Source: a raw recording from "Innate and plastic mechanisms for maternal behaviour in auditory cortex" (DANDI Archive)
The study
Pup distress calls can lead female mice to retrieve isolated pups, and virgins can learn to do so while co-housed with a mother and litter. The authors imaged excitatory or inhibitory auditory cortical neurons in females during pure tones, recorded pup calls and calls morphed to be faster or slower, to ask how much call sensitivity is innate and how experience and oxytocin shape it.

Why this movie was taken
It is one of many recordings, a baseline pure-tone session from C57BL/6 virgin female NV32 before co-housing; the same mouse was also imaged after she began retrieving. Tones were in half-octave steps, but their times are not stored. One grey panel shows excitatory neurons in vivo; a cell brightens as calcium rises with firing. The indicator's name, depth and scale are not recorded. Raw rate 3.9 Hz (0.256 s per frame); the clip is 59.14 s, raw frames 700-933 of 1450. It has a 3-frame (0.8 s) running mean, slight smoothing, fixed contrast and gamma 0.7. Motion and bleaching are uncorrected, so shifts in position or focus can also change brightness. The excerpt was not chosen for its content and may be uneventful.

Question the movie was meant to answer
Do excitatory neurons in a pup-naive female change in brightness during a tone session, and if so which ones, when and for how long?

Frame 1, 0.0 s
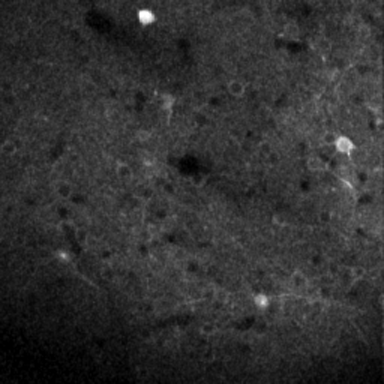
Excitatory neurons of a virgin female's auditory cortex are being filmed here with a calcium sensor inside them. When thalamic and local cortical input makes such a neuron spike, calcium enters through voltage-gated channels and the sensor brightens; pumps and exchangers then clear the calcium, typically over a second or so. Each auditory neuron usually prefers a limited range of frequencies, and firing is often sparse, so a tone should recruit only some cells. This session asks which cells respond before the female has lived with pups.

At this moment most of the population appears to be at low calcium. Many somata are faint rings, as expected if the sensor fills a thin shell of cytoplasm and is kept out of the nucleus, and they barely stand out from the neuropil, the mesh of dendrites and axons between them. The larger dark gaps are probably blood vessels, and the small round ones unlabelled or weakly labelled cells. A few somata are far brighter, one of them uniformly filled, and some have visible processes. One frame cannot separate firing from heavy expression; uniform filling often marks sensor-overloaded or unhealthy cells. Only a rise and decay against each cell's own baseline would indicate activity.

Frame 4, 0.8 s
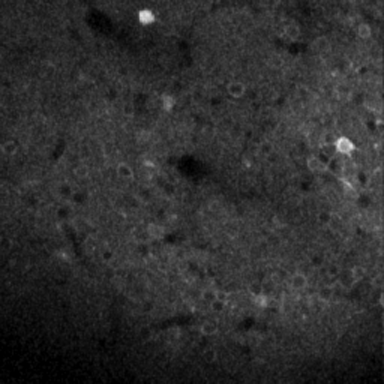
Several neurons are probably clearing calcium together, after activity that ended at or before the first frames. Over 0.8 s the bright soma low in the field and the one at lower left each lose about 40% of their signal, and the filled soma near the top loses about a quarter; the long thin processes beside the two lower cells fade with them. The neuropil between the cells dims too, by roughly 7%. Meanwhile the vessels and the dark cell-sized gaps keep their places and outlines, so another slice through the tissue is a poor explanation for the main losses. A very small change of depth could still help hide the thinnest processes.

Scattered somata and neuropil falling at once suggest that the cells shared a bout of input, from a sound or from the cortex itself, but no rise is seen, so this is an inference from the decay alone. The ringed neuron at right stays bright around its darker nucleus, so the dimming is not the whole field losing light.

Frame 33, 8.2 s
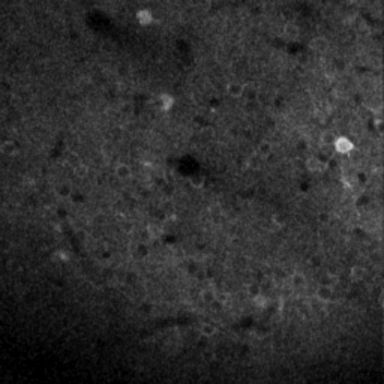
The filled neuron near the top finishes clearing a large calcium load, falling smoothly to a steady low level by about 6 s and covering half of that fall in the first 1.6 s. The tissue around it holds still: dark cell-sized gaps keep their contrast to within about 4%, so depth shift cannot account for the fade. It is probably the tail of a burst fired before the film began.

Other neurons rise briefly and one at a time. The ringed neuron at upper right more than doubles between 3.8 and 4.9 s and is nearly back a second later, while the strong soma at right stays steady; a short burst of spikes fits best. The irregular soma above the central vessel brightens by about 40% near 6.9 s and recovers within a second. The soma low in the field gives a second, smaller rise near 2.3 s. From about 6.5 s a curved rim of cytoplasm against the central vessel brightens, peaking near 7.9 s; with its neighbours unchanged, calcium in that cell is likelier than a new focal plane. Firing is therefore sparse and scattered, and without tone times none of it can be called a sound response.

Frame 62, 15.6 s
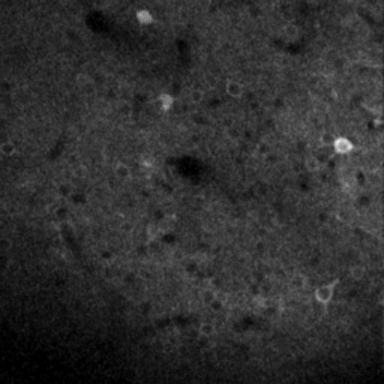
The filled neuron near the top fires, giving the largest calcium transient so far. Its soma starts to brighten at about 9.3 s and reaches display maximum by 10.5 s as thin processes light up on several sides; the processes are gone by 11.8 s and the soma fades over the next four seconds or so. A burst of spikes invading the dendrites, then slow calcium clearance and sensor unbinding, would produce this fast rise and slow decay. The strong soma at right and the irregular one above the central vessel dim by less than a tenth meanwhile, so a small shift may contribute but cannot explain so large a rise. The slow somatic decay resembles this cell's fade at the start of the film, supporting the idea that the film opened on the tail of a burst.

Other neurons brighten at different times: a small spot right of the vessel at 9.5 s, a partial rim farther down near 12 s, and at 13.1 s a ringed neuron below and to the right of the filled cell, which roughly doubles and recovers within a second. The neuropil swells by about 7% near 12.5 s, so wider activity may accompany the single cells. At 15.6 s a lower-right neuron's cytoplasm and processes stand out around a dark nucleus; its decay is still to come. Whether tones drive any of this is unknown.

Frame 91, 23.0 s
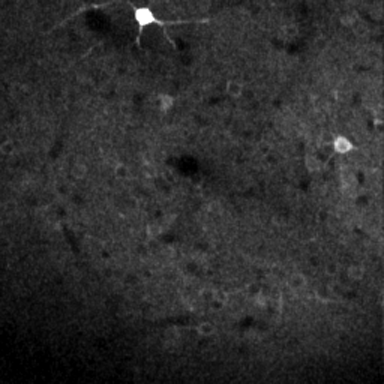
The filled neuron near the top fires repeatedly. Its calcium rises between 17.7 and 18.2 s, falls to less than half by 21.8 s, then rises again by 22.5 s, each time lighting slender, probably dendritic, processes. After the first rise these are gone by 19.5 s while the soma is still bright, as expected if thin branches with high surface-to-volume ratios clear calcium faster. The cell is therefore still active despite its filled appearance, which makes sensor toxicity less likely but does not rule it out. Onsets since 9.3 s are roughly 8.4 and 4.4 s apart, near a two-to-one ratio, but that cannot be tied to tones without their times.

Neither rise needs a change of depth: dark gaps keep their contrast, and the strong soma at right does not dim as the branches appear.

Other cells fire briefly and separately. The lower-right neuron peaks near 15.9 s and is back to a faint partial rim by about 17 s. The spot right of the vessel more than doubles at 16.6 s, and the irregular soma above the vessel brightens by about a quarter near 21.4 s. The cell against the vessel also rises near 22.5 s. Firing remains sparse.

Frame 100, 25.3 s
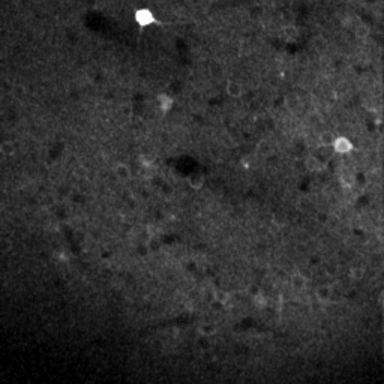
The filled neuron near the top is coming down from its third burst, and its branches recover before its soma. The longest process is much dimmer by 23.6 s and the others shorten and fade by about 25 s, while the soma stays at display maximum, which hides any decay there. Faster clearance in thin branches fits, because the dark gaps and vessels around the cell keep their outlines.

The cell against the central vessel now brightens, its rim roughly doubling from 23.6 s to a peak near 24.8 s before it dims. With the surrounding tissue steady, this is probably calcium in a cell that fires now and then, and its earlier appearance near 8 s can be read the same way. Two small points, right of the vessel and farther up, appear near 25.1 s, each at least doubling; they are probably dendrites or axons in cross-section carrying calcium.

The neuropil also rises by about 5% over the last two seconds, so the single cells may be part of a wider, weak swell of activity. The strong soma at right stays nearly steady, and most ringed neurons show no clear rise.

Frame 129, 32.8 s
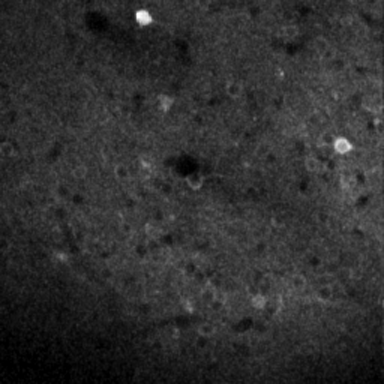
The filled neuron near the top fires a fourth large burst and then adds a smaller one. Its branches are nearly invisible at 26.6 s, light up on several sides by 27.9 s and are mostly gone by 29.2 s, while the soma stays near maximum. The soma has dipped by about a fifth at 31.0 s when it brightens again until 31.7 s, with only a faint return of its branches. Fast-clearing dendrites and a slow soma explain the pattern. Onsets since 17.7 s are now about 4.4, 5.1 and 3.9 s apart, which could suit a repeated stimulus or intrinsic bursting; without tone times neither can be chosen.

The irregular soma above the central vessel gives a clear transient of its own: it doubles between 28.7 and 29.4 s, lights a short process and is nearly back by 30.2 s while its neighbours hold still. A ringed neuron below and to the left of the vessel also doubles near 26.1 s and recovers within a second. The point right of the vessel flashes twice, near 26.7 and 28.7 s.

The rim against the vessel is quiet from 26.6 to 31.5 s and brightens again by 32.8 s, when the point farther up also returns. The tissue is steady, so these probably report a new round of activity. The strong soma at right barely changes.

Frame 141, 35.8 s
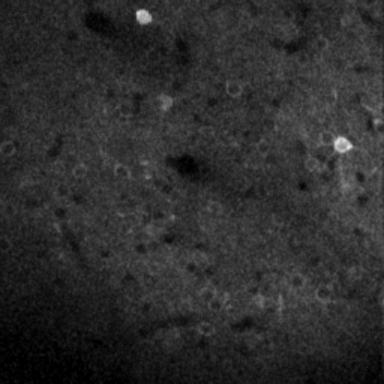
Several neurons share a brief calcium rise near 33.3 s. The cell against the central vessel brightens about sixfold from its quiet level and lights a thin process. The filled soma low in the field doubles, the lower-left cell roughly triples, a second soma and process to the left of the low one brighten more gradually, and the small point farther up flashes. The neuropil rises by about 7% with them. Dark gaps, if anything, sharpen slightly as the neuropil brightens, and cells elsewhere keep their outlines, so a change of depth explains little of this. Shared input recruiting scattered cells is the better reading; whether a tone supplied it is unknown.

The cells recover at different speeds. The low soma is almost back by 34.3 s, while the vessel cell fades until about 35.8 s, perhaps because its load was larger or its firing continued. The point right of the vessel brightens separately, near 35 s, and the lower-left cell shows a smaller second rise then.

The filled neuron near the top does not join the shared rise. It keeps losing calcium until 34.6 s, then climbs again by about a quarter without visibly lighting its branches, as a little renewed firing would do.

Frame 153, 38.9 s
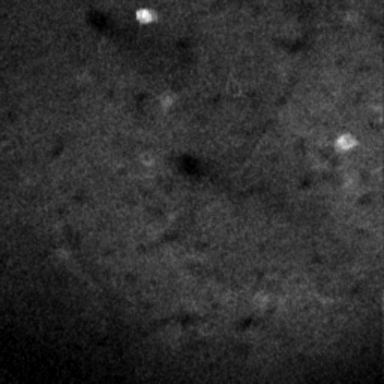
The filled neuron near the top fires a fifth large burst, and the tissue around it is steady enough to read the signal as calcium. Between 35.8 and 36.4 s its soma jumps to display maximum and fine branches light up on several sides, while the ringed neurons, the strong soma at right and the dark cell-sized gaps hold their outlines. A depth shift should have changed those neighbours too. The branches dim by 36.9 s, recover slightly near 37.4 s as if a few more spikes followed, and are nearly gone by 38.4 s with the soma only beginning to fall, again consistent with faster clearance in thin dendrites.

No other neuron joins it strongly, although the irregular soma above the vessel rises by about a quarter near 36.8 s. The burst follows the smaller rise of 31 s by about 5 s, so the earlier spacing still roughly holds; a regular stimulus or the cell's own rhythm could set it.

At 38.9 s the brain moves abruptly: most rings vanish together and both bright somata are displaced and smeared, partly by the frame averaging. Their dimming there cannot be read as falling calcium.

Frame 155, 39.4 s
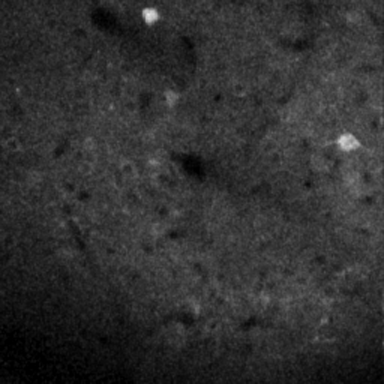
The brain is settling after its abrupt movement, and the return of cellular detail reflects steadier tissue rather than renewed firing. At 39.2 s the field is still smeared; by 39.4 s dark cell-sized gaps, faint rims and a narrow, probably capillary, gap at left sharpen together. The central vessel and the cells around it move the same way, as a tissue shift would make them do.

The strong soma at right now shows a thin process on either side. A burst of spikes could light its dendrites, but the soma does not clearly brighten and the processes emerge as everything else sharpens, so better focus or a new depth is likelier. The short processes at lower right, already faint at 39.2 s, carry the same doubt.

The filled neuron near the top is compact again, slightly dimmer and without visible branches. That fits continued calcium clearance after its fifth burst, though the movement prevents any reliable reading of the decay.

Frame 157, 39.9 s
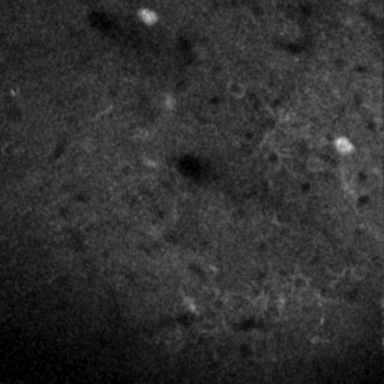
The brain has not settled, as I suggested at 39.4 s; it slides to another depth, and this exchange of cells says little about firing. The neuron above and to the right of the central vessel goes from a partial arc of cytoplasm to a complete ring around a dark nucleus. Fine processes, probably dendrites or axons, emerge between the vessel and the strong soma at right, and new rims appear at lower right. Meanwhile the capillary-like gap at left fades, and both bright somata shift the same way. Coordinated firing could brighten some cells, but would not remove a vessel or move somata.

The strong soma at right loses both thin processes within half a second while its body stays bright and becomes more compact. Fast dendritic clearance could contribute, but with no preceding somatic rise this supports the earlier reading that focus exposed them. The filled neuron near the top dims slightly and shows no branches, which could be continued calcium decay or the new depth.

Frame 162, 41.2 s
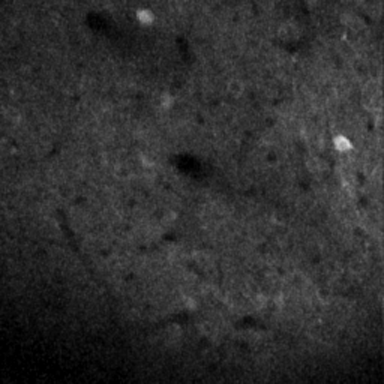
The brain eases back from its abrupt movement, drifting through depth more slowly, and most cells change because they leave the optical section. The fine processes between the central vessel and the strong soma at right disappear by about 40.5 s, and the ringed cells at lower right fade over the same second. Meanwhile a narrow, probably capillary, gap appears at lower left by 40.2 s and stays, and the central vessel's outline lengthens. Falling calcium could dim neurites and rings, but could not bring a vessel into view.

The filled neuron near the top dims gradually without clear branches, which suits continued calcium clearance after its fifth burst, though depth may contribute. About 5 s have passed since that onset, yet its soma has not brightened again, so the earlier spacing is not repeating on time. The strong soma at right stays bright. A small point appears at upper right by 41.0 s, either an active neurite or one newly in focus. No cell shows a convincing transient.

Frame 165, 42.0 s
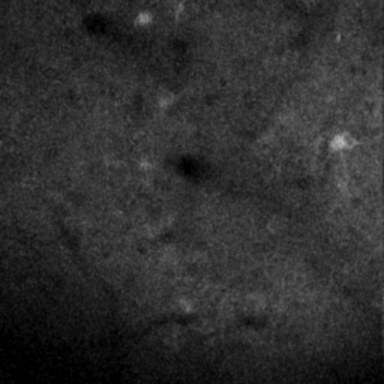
The brain is moving through depth again, so my earlier reading that it was easing back was premature. From 41.5 s the ringed neuron above and to the right of the central vessel and most dark cell-sized gaps blur away, and by 42.0 s the capillary-like gap at lower left is fading too. Falling calcium would not erase unlabelled gaps or a vessel; a new slice, with some averaging across the motion, would.

The strong soma at right changes from a compact body with a slightly darker centre to a dimmer, broader one with a process on its outer side and, by 42.0 s, a fine one below. The section has probably moved toward its edge, where dendrites leave; a burst should have brightened the soma.

The filled neuron near the top dims further, through depth, calcium clearance or both. A short process appears beyond it at 42.0 s, but with no somatic rise it is probably newly in focus. No cell shows a convincing transient.

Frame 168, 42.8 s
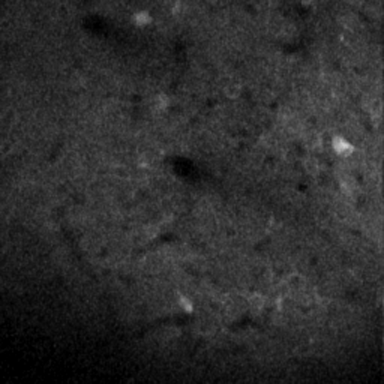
The brain is moving back toward a depth seen earlier, and the returning cells reflect that slice rather than new firing. The ringed neuron above and to the right of the central vessel reappears around its dark nucleus by 42.8 s, along with dark, cell-sized gaps, a vessel-like gap near the upper right edge and fine rims at lower right. Spiking could brighten rims, but would not also restore unlabelled gaps. A partial rim near the right edge sharpens at 42.2 s and then weakens, so the section is still moving.

The strong soma at right loses its outer process by 42.2 s and becomes a compact, brighter body, probably because the section again crosses its middle. The second low soma, to the left of the one that was bright at the start, brightens steadily into an elongated body with a tapering end. A calcium rise is possible there, but its neighbours sharpen too, so focus is the safer reading.

The filled neuron near the top stays dim and unbranched, with no clear new burst more than 6 s after its fifth large one began.

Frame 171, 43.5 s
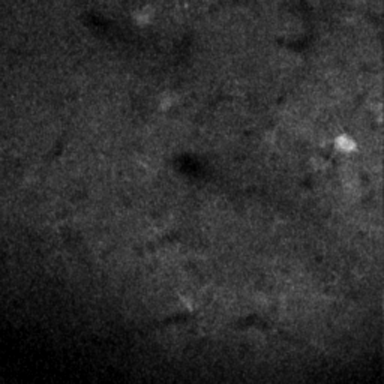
The brain passes through the earlier slice without stopping there, so cells again leave the optical section rather than falling silent together. By 43.5 s the ringed neuron above and to the right of the central vessel and the fine rims at lower right have faded, but so have many dark cell-sized gaps. The capillary-like gap at lower left is clear at 43.0 s and nearly lost by 43.5 s, which calcium clearance could not do.

The strong soma at right shows a darker nucleus at 43.0 s, so the section then crosses its middle. By 43.3 s the centre has filled in and fine processes, probably dendrites, emerge from its upper side. The section has probably moved toward the edge of the cell; a burst is possible, but the body does not clearly brighten.

The second low soma shrinks to a thin, dim streak, supporting focus as the cause of its recent rise. The filled neuron near the top becomes dimmer and more diffuse, with no new burst.

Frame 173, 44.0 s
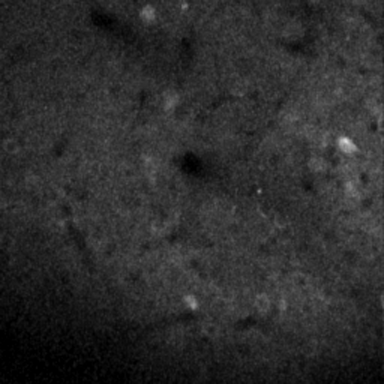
The brain shifts through depth again, bringing back somata and a vessel that had left the optical section half a second earlier. The capillary-like gap at lower left returns by 44.0 s as faint rings emerge at the left edge and lower right. Spiking could brighten the rings, but not restore the vessel, so one tissue movement explains both better.

The second low soma thickens from a streak into a compact body, repeating its earlier focus-linked change. The strong soma at right loses the fine processes on its upper side and becomes smoother, tapering outward, as if the section now crosses another part of the cell.

The filled neuron near the top becomes more compact and slightly brighter, but lights no branches, unlike in its large bursts, so a sixth is not supported. A small point right of and below the central vessel appears by 43.8 s and strengthens; it is probably a neurite coming into focus, though local calcium entry is possible.

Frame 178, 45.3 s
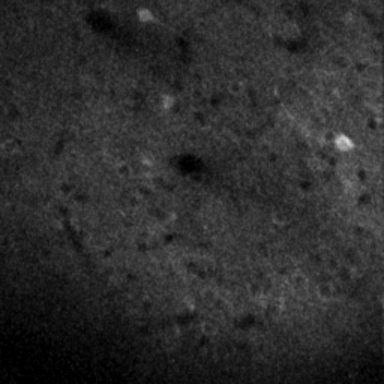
The brain keeps sliding through depth, and the section now moves smoothly from one layer of cells to another. By 45.1 s thin rims of cytoplasm around dark nuclei, including the neuron above and to the right of the central vessel and several at lower right, have sharpened along with unlabelled cell-sized gaps. Meanwhile the second low soma, strongest near 44.3 s, fades to a faint remnant. Firing cannot add gaps, so focus again explains this exchange best.

The strong soma at right shows its darker nucleus by 44.8 s, as if cut through its middle. At 45.3 s a long, thin neurite appears, running toward it from the upper left, much as fine processes did near 39.9 s; it may be its dendrite or a passing fibre. The soma barely brightens, so the neurite's appearance is weak evidence of firing.

The small point below and right of the vessel elongates and disappears by 45.3 s, supporting a neurite crossing the section. The filled neuron near the top shows no clear sixth burst, about 9 s after its fifth.

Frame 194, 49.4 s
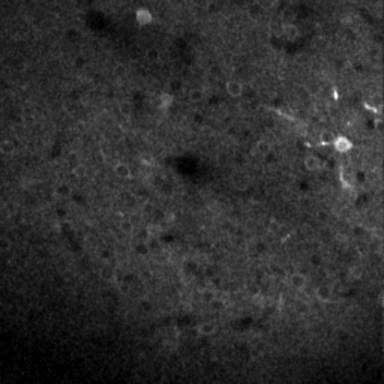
A set of neurites around the strong soma at right fills with calcium, in the sharpest event of this part of the film. Between 48.9 and 49.4 s segments light up together: a beaded process on the soma's inner side, a branch below, a longer neurite to the upper left, and separate pieces above and toward the right edge, the brightest of them more than doubling. The ringed neurons and dark cell-sized gaps beside them keep their outlines, so a depth shift is a poor explanation. The inner process was already faintly in focus from 47.4 s, which favours calcium entry.

The soma itself brightens by only about 5%, and it is not at display maximum, so a large somatic rise is not being hidden by the display. Its dendrites may have been invaded by spikes while its own sensor was already near its limit, or the calcium may have entered mainly in the neurites. Some pieces may belong to another cell, because their connections are not visible.

The brain has steadied since about 47.4 s. The filled neuron near the top relights no branches and its soma has barely begun to brighten, so it does not fire one of its large bursts here. Any link to a tone remains unknown.

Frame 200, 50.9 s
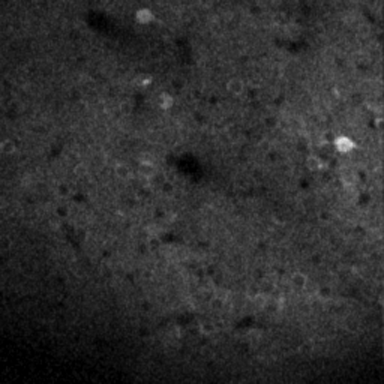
The neurites around the strong soma at right clear their calcium quickly. The beaded inner process, the lower branch, the upper-left neurite and the separate pieces peak near 49.7 s, lose at least half of their rise by about 50.2 s and are nearly gone by 50.4 s. They follow one time course, which fits branches of a single cell, but the strong soma gives only weak support for being its source: it neither rose much nor falls with them.

Most of the fade precedes any movement. A slight shift follows at 50.7 s, when the soma's darker nucleus partly fills in and nearby rings weaken, while the dark cell-sized gaps persist.

A small spot above and left of the irregular soma appears at 50.7 s and has tripled by 50.9 s. With the gaps around it unchanged, it is probably a newly active cell or neurite, although the slight shift leaves some doubt. The filled neuron near the top brightens by about 30% between 49.2 and 49.9 s, then subsides, with at most a faint short process. That is far below its large bursts, but it overlaps the neurite event, so a little shared input is possible.

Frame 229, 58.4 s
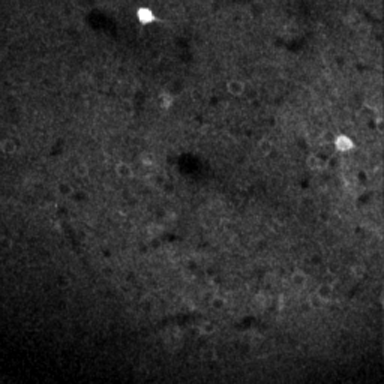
The filled neuron near the top fires its sixth large burst, nearly 19 s after its fifth. Its soma stays dim through 54.5 s, brightens around a slightly darker centre at 54.8 s, and reaches display maximum with branches lit by 55.3 s. The rings, gaps and vessels elsewhere keep their outlines, so calcium entry explains this far better than depth. The darker centre suggests that the sensor is at least partly kept out of the nucleus, which weakens my earlier concern about an overloaded cell. After a slow decline the soma rises slightly again near 57.6 s, and a thin process is still visible at 58.4 s, so a second, smaller burst probably followed.

The strong soma at right stays nearly steady and relights no branches. The spot above the irregular soma peaks near 51.2 s, at several times its resting level, and is gone by about 52.2 s; a point above and right of the central vessel more than doubles near 54.8 s. Both last about a second in steady tissue, so brief calcium signals in neurites or small cells are likelier than focus. The 19 s silence breaks the earlier spacing of 4-5 s, although it is close to four such intervals; without tone times the trigger stays unknown.

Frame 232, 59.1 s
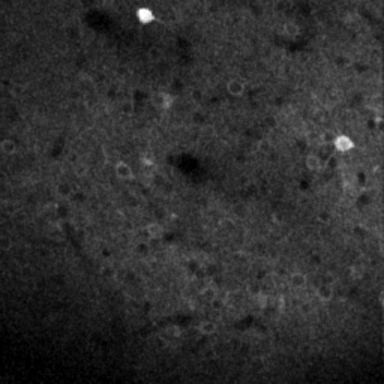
The filled neuron near the top is coming down from its sixth large burst and the smaller rise after it. Its remaining process shortens and dims by 59.1 s, and the soma, though still mostly at display maximum in its core, has begun to fall. A ringed neuron just left of the central vessel slowly brightens by about a tenth at the same time, perhaps the start of a weak calcium rise, but the film ends before any decay. The dark cell-sized gaps hold their contrast, and the strong soma at right stays steady around its slightly darker nucleus.

Over this minute, then, some neurons do change with calcium, but sparsely. The filled cell bursts repeatedly, its soma outlasting its branches by seconds; neurites around the strong soma light once, with little change in the soma; about half a dozen other cells give single rises of about a second, and a few rise together near 33.3 s. Movement dominates only from 38.9 to about 46 s. Without tone times, this shows activity in a pup-naive female, not sound responses or frequency preference.

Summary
Auditory cortical excitatory neurons admit calcium when they spike, and the sensor brightens until the calcium is cleared. Over this minute, firing looked mostly sparse. The filled neuron near the top opened on the tail of a transient, then gave six large bursts, with onsets near 9.3, 17.7, 22, 27, 36 and 54.6 s, and smaller rises near 31 and 57.5 s. Its dendrite-like branches lit and faded within a few seconds, while its soma stayed bright longer. Neurites around the strong soma at right lit once, at 48.9-50.2 s, but that soma changed by only about 5%. Several other cells rose once or twice for about a second. A few scattered cells rose together at 33.3 s, with the neuropil about 7% brighter, so some activity was shared.

Tissue movement dominated only from 38.9 to about 46 s, when rings, vessels and unlabelled gaps were exchanged together. Before that the dark cell-sized gaps kept their contrast to within about 7% after the first half-second, so most earlier brightness changes are better read as calcium.

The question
Partly. Some neurons in this pup-naive female change brightness through calcium. The clearest is the filled cell, as at 35.8-36.4 s and 54.5-55.3 s, when its neighbours held their outlines. Its branches stayed lit for about 1-3 s and its soma for several seconds, although saturation hides the true peak and decay. Clear single-cell rises, each lasting about 1-1.5 s in this averaged film, came from the upper-right neuron (4.9 s), ringed neurons (13.1 and 26.1 s), the lower-right neuron (15.9 s) and the irregular soma (29.4 s, doubling). The cell against the central vessel, the low soma and the lower-left cell rose together at 33.3 s. Most cells showed no clear rise, but weak responses could be missed. The movie cannot show whether tones drove anything, because their times are missing.

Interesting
1. In the filled cell, branches recovered before the soma in every large burst that could be followed. Slower somatic than dendritic kinetics have been reported with GCaMP6s in layer 5 neurons of visual cortex (PMC6974354), and faster clearance in thin dendrites could explain it. I am fairly confident of the pattern, less so of the cause, since soma saturation exaggerates it. Faster, unsaturated imaging with a static second fluorophore would test it.

2. The filled cell's large and small onsets from 17.7 to 36 s were 4-5 s apart, and its roughly 19 s quiet spell, spanning the brain movement, is close to four such intervals. A repeated tone or intrinsic bursting could set this, but the spacing was noticed after the fact and rests on few events. A change of state is also possible: in other work locomotion reduces auditory cortical responses to sound on average while ongoing activity rises (PMC10499203). Recording tone times, running and pupil size would separate these.

3. The neurites around the strong soma at least partly doubled while the soma hardly changed and was not saturated on the display. Its sensor could already be near its limit, the calcium could have entered mainly in dendrites, or the neurites could belong to another cell. Tracing the branches in a depth stack and recording the soma electrically would decide.

4. The 33.3 s event joined scattered cells with a neuropil swell. Neuropil signals reflect many axons and dendrites (PMC5519560), so this may be one volley of shared input. That it was sound-evoked is only a guess; aligning such swells to tone times would test it.

